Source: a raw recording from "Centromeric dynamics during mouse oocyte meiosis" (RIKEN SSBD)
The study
Confocal time-lapses of mouse oocytes in meiosis, on SUMO, PIAS ligases (SUMO E3 ligases), Sgo2 and PP2A at centromeres, and on centromeric cohesion.

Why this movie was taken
It is one of several recordings of oocytes expressing dominant-negative PIAS tethered to kinetochores through CENP-C, with a Rec8 fragment between them. Rec8 is a meiotic cohesin subunit cut by separase. By its name, the fragment here is cleavable; companion movies use a non-cleavable one (nc), apparently for comparison. Left panel: fluorescence, maximum projection of 10 planes 2.6 µm apart; green is mNeonGreen on the fusion, magenta is H2B-mCherry (chromosomes). Right panel: transmitted light, middle plane only. 145 frames, about 5.58 min apart, 0 to 803.1 min; 0.119 µm per pixel, 30 µm field. The stage at the first frame is not recorded and no stimulus time is given. Whole-field jumps are probably microscope re-centring. Images are smoothed, gamma 0.8, with fixed contrast per channel, so a weak channel may show mostly background; bleaching is uncorrected. One frame is missing and black. The recording was not chosen for what it shows and may be uneventful.

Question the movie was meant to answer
Where and when is the tethered fusion visible, and how do the chromosomes behave over time in its presence?

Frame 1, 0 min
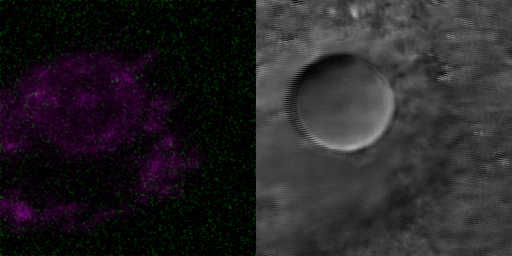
The cell is a mouse oocyte still in prophase I arrest, with its germinal vesicle (the large oocyte nucleus) intact. The smooth sphere about 12 µm across is most likely its nucleolus: H2B-mCherry chromatin coats the same circle, which argues against an oil droplet, and smooth nucleoplasm lies beside it before the granular cytoplasm begins. Further chromatin patches sit away from the nucleolus, some probably near the nuclear envelope. The chromatin is diffuse, with no individual bivalents yet.

In normal meiosis, the envelope breaks down, homologous pairs condense and a spindle aligns them. Separase then cleaves Rec8 on chromosome arms, so homologues part at anaphase I, while Sgo2–PP2A protects centromeric Rec8 and keeps sister chromatids together until meiosis II.

The fusion uses CENP-C to bring dominant-negative PIAS to kinetochores, presumably to disturb local SUMO signalling. By its name the order is mNeonGreen–PIAS(dn)–Rec8 fragment–CENP-C, so a cut in the linker should free mNeonGreen and PIAS together and leave CENP-C behind. Centromeric mNeonGreen should therefore report uncut fusion, provided little new fusion replaces it.

At present mNeonGreen shows only scattered noise and no centromeric foci, so the fusion is either not yet made in quantity or below detection.

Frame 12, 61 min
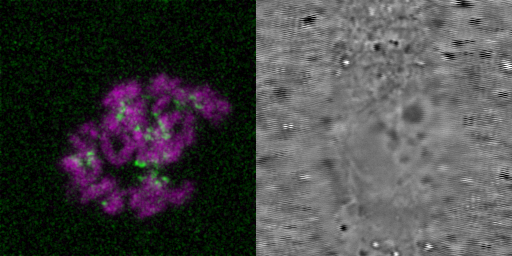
The oocyte has resumed meiosis, so the first frame was probably a germinal vesicle already about to leave arrest. CDK1 activation presumably drives what follows. The nucleolus stays whole to 45 min, then collapses within one interval: by 50 min only small round remnants, the largest about 3 µm across, are left. This supports its identification as a nucleolus rather than a droplet. The border between smooth nucleoplasm and granular cytoplasm is still partly visible at 45–50 min and gone by 56, indicating envelope breakdown.

Chromatin released from the nucleolar surface draws together and condenses, which concentrates H2B-mCherry. By 61 min some bivalents are resolved, including ring-shaped ones, as expected when crossovers and arm cohesion still link homologues.

mNeonGreen foci are absent or ambiguous at 50 min, faint at 56 and clear at 61 on the chromosomes, fitting centromeric recruitment through CENP-C. This abrupt loading coincides with loss of the nuclear border, so it probably reflects access after envelope breakdown, or cell-cycle-dependent CENP-C binding; gradual synthesis alone explains it less well. Separase cleavage is not expected this early.

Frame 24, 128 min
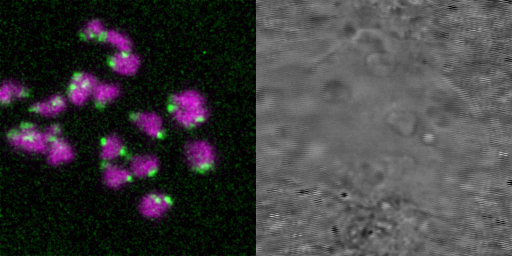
The oocyte is now in prometaphase I, resolving its chromatin into separate bivalents and spreading them apart. The crowded, partly looped chromatin at 61 min shortens into compact bodies by about 95–106 min, presumably through condensin, and H2B-mCherry signal rises as it packs. The bivalents then disperse to at least 25 µm across, with no plate yet.

Meanwhile a smooth, organelle-poor zone around them gains a clear border by 84 min, about 14 µm across its short axis, and grows to roughly 20 µm. Because it enlarges with the chromosome cloud, it is probably the forming spindle pushing bivalents outward, as in other mouse oocytes; microtubules are unlabelled, and residual nuclear or ER membrane could form the border.

mNeonGreen foci brighten mostly before 95 min and then persist at bivalent edges, where telocentric mouse centromeres lie. Some bivalents carry foci at opposite ends, suggesting homologous centromeres being pulled apart while arms stay linked; others show them on one side, perhaps through projection. Nothing indicates Rec8 cleavage.

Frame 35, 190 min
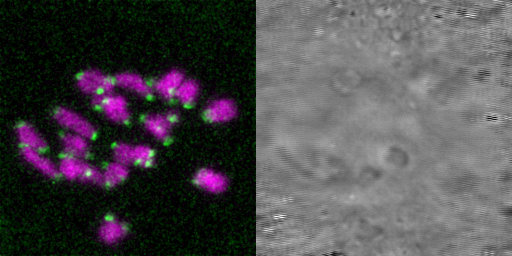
The oocyte is still in prometaphase I, now drawing its bivalents together and putting them under tension. Until about 178 min they remain spread out and reshuffle, then those at one edge move inward by several micrometres, so by 190 min most occupy a looser band roughly 14 µm across. This is probably early congression by kinetochore–microtubule attachments and motors, although spindle rotation could narrow the projection too.

Many bivalents lengthen, with mNeonGreen foci at opposite ends and their long axes roughly parallel. This suggests opposing pull on homologous centromeres, resisted by chiasmata and intact arm cohesion. Three bivalents lag outside the group. Their visible foci face inward, and one keeps this arrangement throughout, so projection alone is a weaker explanation there than before; they are probably not yet bioriented.

The fusion stays centromeric despite the PIAS interference, and no homologues have parted, giving no sign of separase activity.

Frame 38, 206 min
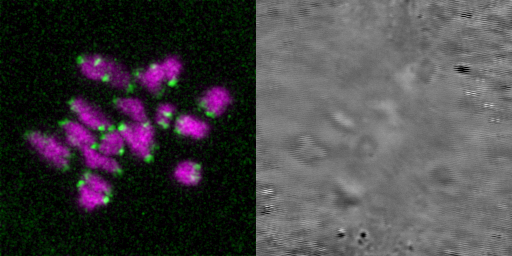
The oocyte remains in prometaphase I and is still sorting attachments, with individual bivalents crossing several micrometres in opposite directions instead of settling on a plate. The lower of the two bivalents outlying on one side of the group has moved back toward its neighbours, with its mNeonGreen foci leading. A bivalent from the group's edge, its foci facing outward, has meanwhile moved away, again with centromeres first. Such movement suggests kinetochores being drawn along microtubules, perhaps toward different poles, before both homologues are stably attached.

The third outlier closes toward the group, most clearly between 201 and 206 min, and now shows foci on opposing sides; this may be early biorientation, though an overlapping neighbour could contribute. Elongated bivalents in the middle keep opposed foci, consistent with maintained tension. Since one bivalent has left as others returned, the earlier band was only partial, reversible congression. The fusion persists at centromeres, and no homologues have visibly separated.

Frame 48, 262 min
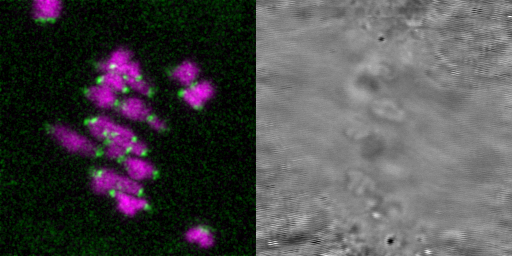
The oocyte is now assembling a metaphase I plate, but it is incomplete. Most bivalents first line up along a curved front, by about 234 min, then close into a column roughly 20 µm long and 7–8 µm wide at 262. They stretch side by side across it with mNeonGreen foci at opposite ends, as expected for bioriented homologues pulled poleward while arm cohesion holds. The organelle-free zone also extends to both sides of the column, fitting a bipolar spindle.

Four bivalents remain outside and stay compact, so they are probably under less tension. One seems to travel around the end of the plate from one side to the other between 234 and 262 min, perhaps changing poles. Another drifts away from the opposite end, so alignment is still reversible. Such stragglers also occur in normal oocytes about 3.5 hours after envelope breakdown, so they cannot yet be blamed on the PIAS fusion. The fusion stays centromeric and no homologues part, arguing against separase activation.

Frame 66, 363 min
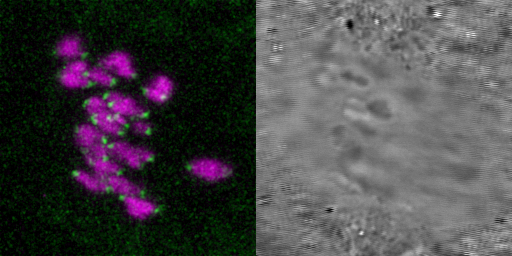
The oocyte keeps its metaphase I plate but cannot hold it stable: some bivalents return to the column while others leave. One of the paired stragglers merges with the plate's end at about 279 min, whereas its compact partner stays outside and is only a few micrometres away by 363. From 296 min, elongated bivalents appear off the plate on the same side, with mNeonGreen foci at opposite ends. One lies nearly 12 µm from the plate's axis by 363; its exact path is uncertain because similar bivalents pass close by.

Being off the plate therefore need not mean lacking tension, as I suggested for the earlier compact outliers. These stretched bivalents may be bioriented but pulled unequally, or have unstable attachments that are being corrected. The PIAS fusion could contribute, but this movie alone cannot show it.

The fusion remains at centromeres and no homologues visibly part, so separase is probably still restrained about five hours after envelope breakdown, which is not late for a mouse oocyte.

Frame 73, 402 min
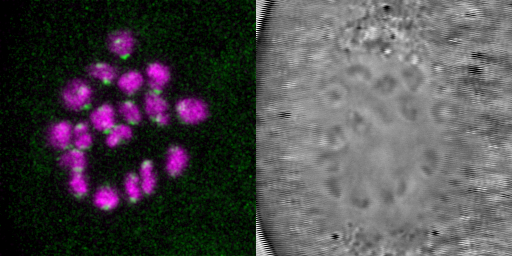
The spindle has probably turned from a side view toward an end-on view, so the plate has not necessarily fallen apart. Up to about 374 min most bivalents still lie side by side across the plate. Gaps open by 379, and by 390 they form a loose ring that persists to 402. Many now look shorter and rounder, with mNeonGreen foci over their bodies, as expected when stretched bivalents are seen along the spindle axis. The organelle-free zone also changes from a broad band to an oval enclosing the ring. Genuine scattering with loss of tension could contribute, because some bivalents still lie lengthwise and the ring is uneven.

The oocyte's edge now lies only about 5 µm from the nearest chromosomes, so the spindle may be moving toward the cortex, as in normal meiosis I; rolling of the whole oocyte is an alternative.

About 18–19 bodies are resolvable, near the 20 bivalents expected, and several elongated ones still carry foci at both ends. Homologues therefore seem linked, although separation along the viewing axis would be hidden. The fusion remains centromeric.

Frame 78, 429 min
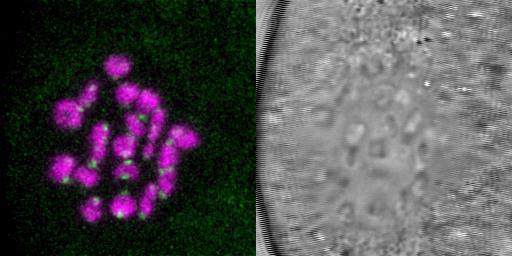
The oocyte is still in meiosis I and has not restored its plate; its bivalents keep reshuffling within the spindle region. The loose ring persists at 407 min, then loses its open centre from about 413 as central bivalents shift a few micrometres into the gap. By 429 several slender bivalents share one long axis, roughly parallel to the nearby cortex, some with mNeonGreen foci at both ends. Some lie end to end along this axis, whereas a plate would hold them side by side.

This weakens my simple end-on reading: the spindle is more likely tilted or turned, with bivalents scattered along it, perhaps through unstable attachments. Rounded bodies may be foreshortened or under less tension. The distance to the cortex stays near 5 µm, so nothing here supports continuing migration.

About 19 bodies remain resolvable. One small body below a slender bivalent could be a stretched end or a neighbour, so it does not show homologue separation. The fusion remains centromeric, without signs of anaphase.

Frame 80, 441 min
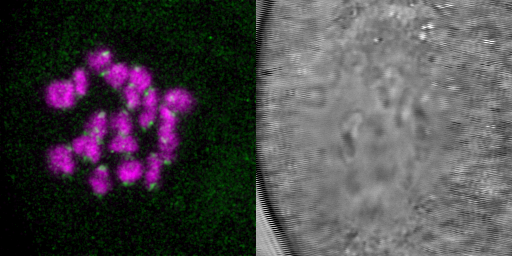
The oocyte is still in meiosis I and still aligning: its bivalents draw slightly closer along the axis parallel to the cortex without forming a plate. The group shortens along that axis from about 20 to 17–18 µm, mainly because bivalents at its lower end move inward, while a gap remains between the upper bivalents and the rest. This may be modest congression, though a further tilt of the spindle could also shorten the projection.

Several bivalents, including rounded ones, now show mNeonGreen foci at opposite ends along this shared axis. Opposing pull on homologous centromeres therefore probably continues there, and round shape need not mean end-on viewing or lost tension. Their scatter along the axis suggests that tension is present without stable positioning midway between the poles.

The small body below a slender bivalent rejoins its outline by 441 min, with foci at both ends of the combined body. This fits transient stretching better than homologue separation, although overlap remains possible. The fusion stays centromeric, and nothing indicates anaphase.

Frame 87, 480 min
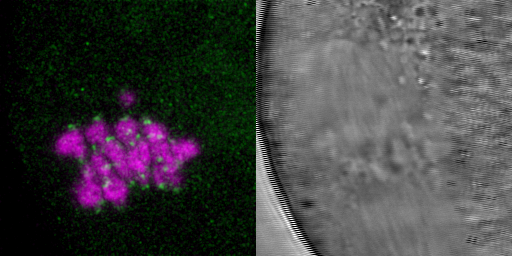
The oocyte is rebuilding its metaphase I plate, about seven hours after envelope breakdown. The upper bivalents close the gap to the rest, shortening the group along the cortex-parallel axis from 17 to about 12 µm by 457 min, then more slowly to roughly 10. Spindle-like striations appear along this axis on both sides by 468 min, so the spindle is now viewed nearly from the side. Tilting into this view would lengthen the group, so the narrowing is mostly real congression, not the further tilt I allowed earlier.

Slender bivalents lie side by side at 468 min with mNeonGreen foci near their ends, consistent with opposing pull. By 480 many look rounder, two protrude poleward, and a small, dim body without a clear focus appears beyond the opposite edge. That body could be a stretched bivalent end, a separated homologue, or a chromosome entering the imaged depth. Without two diverging sets, anaphase is not shown.

The fusion remains centromeric, but its foci have faded by roughly 40% since their peak near 100 min while H2B-mCherry has not. Because homologues are still joined, bleaching or turnover is a likelier cause than separase.

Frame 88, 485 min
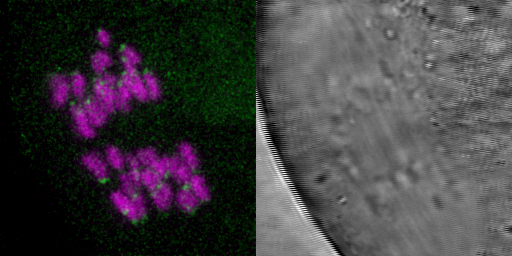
The oocyte has entered anaphase I: within one 5.6-minute interval, about seven hours after envelope breakdown, the bivalents have parted into two sets. Their centres lie roughly 12–13 µm apart, with no visible H2B-mCherry bridge or laggard between them. This implies that APC/C activation has released separase to cleave arm Rec8, letting spindle forces pull homologues apart. Striations across the gap fit a spindle midzone, and the spindle axis still runs roughly along the cortex.

Several chromosomes are slender and trail their arms toward the gap, some with mNeonGreen at the poleward end, as expected for centromere-led movement. The upper set is ragged, led by a small body that may be the outlier seen at 480 min; whether that is a whole homologue or a single chromatid is unresolved.

The two sets carry nearly equal H2B-mCherry, about 49 and 51% of the total. Segregation is therefore roughly even in bulk, although one misplaced chromosome would not show in this measure.

mNeonGreen foci are about as many as before. They dim by about a quarter, but H2B-mCherry dims nearly as much, so depth or movement explains this step and release by linker cleavage is not yet evident.

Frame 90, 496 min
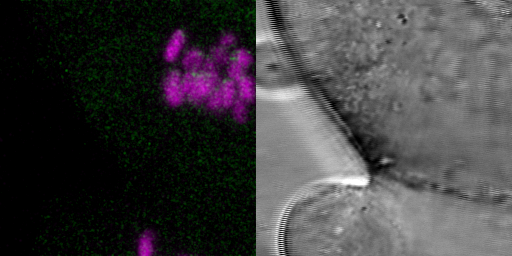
The oocyte is completing anaphase and starting cytokinesis. By 491 min a notch indents the cortex beside the spindle gap, with a thin line running inward from it. By 496 the line is a distinct boundary at least 15 µm long, and the cell bulges on the far side. This probably reflects a furrow, set by the spindle midzone and driven by actomyosin contraction, passing between the chromosome sets. Whether the bulge becomes a normal small polar body or an oversized one cannot be seen yet.

The clear gap between the sets widens from roughly 2 µm to 9 and then about 13 µm, presumably through spindle elongation. No chromosome lies in the visible gap. The lone chromosome beyond the boundary is probably the trailing member of the other set, now mostly out of view, so segregation accuracy remains unknown.

mNeonGreen foci dim further while H2B-mCherry stays bright. This fits release by linker cleavage better than depth alone, but faint foci persist.

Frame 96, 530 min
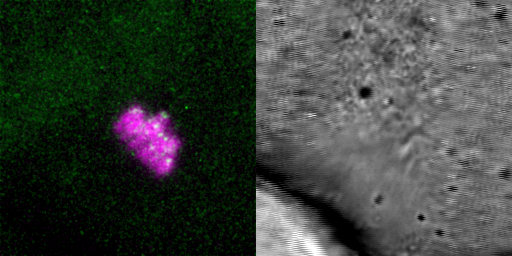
The oocyte is in telophase I: the chromosome set on its side of the furrow draws into one compact mass while staying condensed. At 502 min several bodies are still distinct. The one leading the set joins its neighbours by about 508, and the mass then shrinks from roughly 12 to 9–10 µm along its long axis, mostly by 524 min. No chromosome trails into the gap. No nucleus is visible, as expected since mouse oocytes normally enter meiosis II without an interphase. Faint striations fan from the mass toward the dark boundary, probably remains of the spindle midzone. The partner set is out of view, so neither completed cytokinesis nor equal segregation can be judged.

mNeonGreen foci sit mainly on the poleward side at 502–508 min, then brighten and spread over the mass. H2B-mCherry brightens nearly in step, so crowding or better imaging depth explains most of this. Relative to H2B-mCherry the foci stay at about half their metaphase level, without recovering. This leaves linker cleavage plausible as the cause of their loss and gives little support to reloading of intact fusion, which a small gain could still include.

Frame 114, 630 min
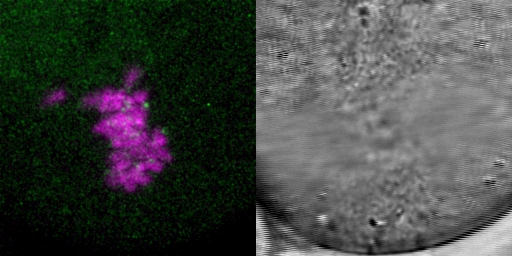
The oocyte has passed directly into meiosis II and is building a new metaphase plate. Its compact chromosome mass lengthens to about 14 µm by 563 min, then spreads to roughly 25 µm by 580, releasing distinct condensed chromosomes with no visible nucleus between divisions. Because many lie parallel to this stretch, a new spindle is probably drawing them along its axis. From 597 min, a long, striated, organelle-poor zone reveals that spindle more clearly, and by 613 most chromosomes have gathered in a column across it.

Alignment remains imperfect: two chromosomes lie off one side at 613 min and one about 8 µm off the opposite side at 630. These could be unaligned sister pairs or prematurely separated chromatids; neither their identity nor a crossing is established.

mNeonGreen foci dim as chromosomes disperse but persist, so crowding probably contributed to the brightening in telophase and fusion reloading is less supported. The partner set remains unseen.

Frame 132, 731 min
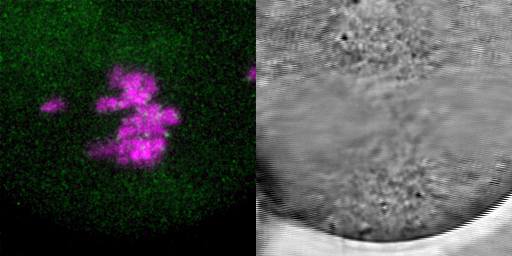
The oocyte keeps its meiosis II spindle but fails to hold a stable metaphase plate. The earlier outlier is gone by 647 min, probably rejoining a row of elongated chromosomes, and the plate is then at its tidiest. From 664 min chromosomes leave again, on alternating sides: one edges off on the side facing away from the earlier outlier at 664, one lies about 10 µm off its original side at 669, and one is again on the opposite side at 680. That last one carries mNeonGreen at its outward end, as expected if its centromere is pulled toward that pole. Whether a single chromosome crosses the plate is not resolved.

Escape is on both sides at once by 708 min, and at 714 two small bodies lie on one side and one on the other. By 731 single bodies lie about 10 and 14 µm from the plate's centre toward opposite poles, while the plate is gapped and ragged. Most chromosomes remain in it, so this is not synchronous anaphase II.

The best-resolved escapees (669–719 min) mostly hold about as much H2B-mCherry as one-twentieth of the set. That fits whole sister pairs with unstable attachments better than single chromatids, which should average half as much, although chromosome sizes vary and overlap blurs the total. No pair is seen splitting. The fusion persists as sparse, faint foci of steady brightness. Its role cannot be judged here without a comparison oocyte.

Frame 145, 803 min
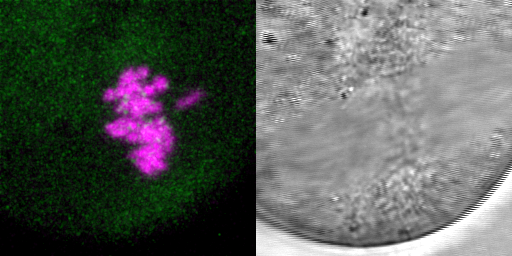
The oocyte remains in meiosis II with its spindle intact, and its chromosome escapes prove reversible. The body near one pole moves in to about 10 µm from the plate's centre by 736 min, is joined by a second on that side at 742–747, and one of the two reaches the plate's edge by 753. On the other side a body lies 5–6 µm off at 747–753 and merges with the plate by 758. No detached outliers remain by 770, probably because they rejoined, though one could have left the imaged depth. By 781 the chromosomes lie side by side in a column about 13 µm long. Escape then resumes: one lies about 11 µm off one side at 786 and a body is back at that edge of the plate by 792, while a slender, dim one sits about 6 µm off the other side at 798–803; they need not be the same chromosome.

Failure to hold the plate was therefore not progressive. Repeated recovery argues against wholesale cohesion loss, although individual single chromatids remain possible. Sparse mNeonGreen foci now often lie inside the column, fitting paired sister centromeres near the equator with arms outward; overlap obscures pairing.

No anaphase II occurs, consistent with the normal metaphase II arrest. The fusion permits meiosis I division, but attributing the unstable alignment to it requires comparison oocytes.

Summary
A mouse oocyte divides its chromosomes by pulling bivalents toward opposite spindle poles while arm cohesion resists. Separase then removes that cohesion, and centromeric cohesion should hold sister chromatids together for meiosis II. This oocyte starts with an intact germinal vesicle (0 min); its nucleolus collapses between 45 and 50 min and its envelope breaks down by about 56. Its bivalents condense and spread by 128 min, then reshuffle in prometaphase (206 min). A plate forms at 262 min but loses bivalents, although many still carry opposed centromeric foci, as expected under tension. It then opens into a scattered group (390–441 min), partly because the spindle turned, and re-forms by 480 min. Homologues separate between 480 and 485 min, implying separase activation, and a furrow cuts between the sets by 491–496 min. The set that stays in view compacts by 530 min without forming a visible nucleus, and disperses onto a second spindle by 580 min. In meiosis II, chromosomes repeatedly leave and rejoin the plate to 803 min, without anaphase II.

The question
The movie answers this partly. The fusion is undetectable at 0 min, faint at 56 and clear from 61 min at centromeric positions, including opposite ends of bivalents (206, 429 min). Foci peak near 100 min and fade by roughly 40% before anaphase, as they also do in companion oocytes with cleavable or non-cleavable linkers, so this fade is not a sign of separase. Relative to H2B-mCherry they then halve between 485 and 496 min and do not recover; the telophase brightening mostly follows H2B-mCherry. By the construct's name mNeonGreen lies beyond the linker from CENP-C, so this drop fits cleavage, as with a chromosome-tethered separase sensor in mouse oocytes (PMC12436617). It is not proof: one cleavable companion showed no such drop. Sparse foci persist to 803 min. Chromosomes condense, congress unstably, segregate at 485 min into sets of nearly equal H2B-mCherry and align imperfectly in meiosis II. Whether every homologue segregated correctly or centromeric cohesion weakened is not shown: the partner set leaves view and sister pairs overlap. Without matched control oocytes, no defect can be attributed to PIAS interference.

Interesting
1. Bivalents with opposed foci leave the plate (296–363 min), and anaphase follows within minutes of realignment at 480 min. Tension may not ensure central positioning, and the checkpoint may have waited for alignment, although meiosis I in mouse oocytes is known to proceed with a few misaligned bivalents (PMC3898714). I am fairly sure of the departures but not of the checkpoint role. Imaging Mad2 and securin, with and without an Mps1 inhibitor, would test it.

2. The meiosis I spindle divides roughly parallel to the nearby cortex, and the furrow isolates a broad bulge (496 min). Incomplete spindle rotation or migration could yield an oversized polar body. Confidence is moderate for the geometry and low for the outcome; whole-oocyte imaging with tubulin and actin markers would settle it.

3. Meiosis II escapes reverse (731–803 min), and the best-resolved escapees (669–719 min) mostly carry about the H2B-mCherry of a whole sister pair. This suggests correctable misattachment more than wholesale cohesion loss, although some single chromatids could be present. Confidence is low to moderate. Chromosome spreads with centromere counts, plus cold-stable microtubule staining, would distinguish these; comparing many oocytes with cleavable and non-cleavable fusions would test the fusion's role.

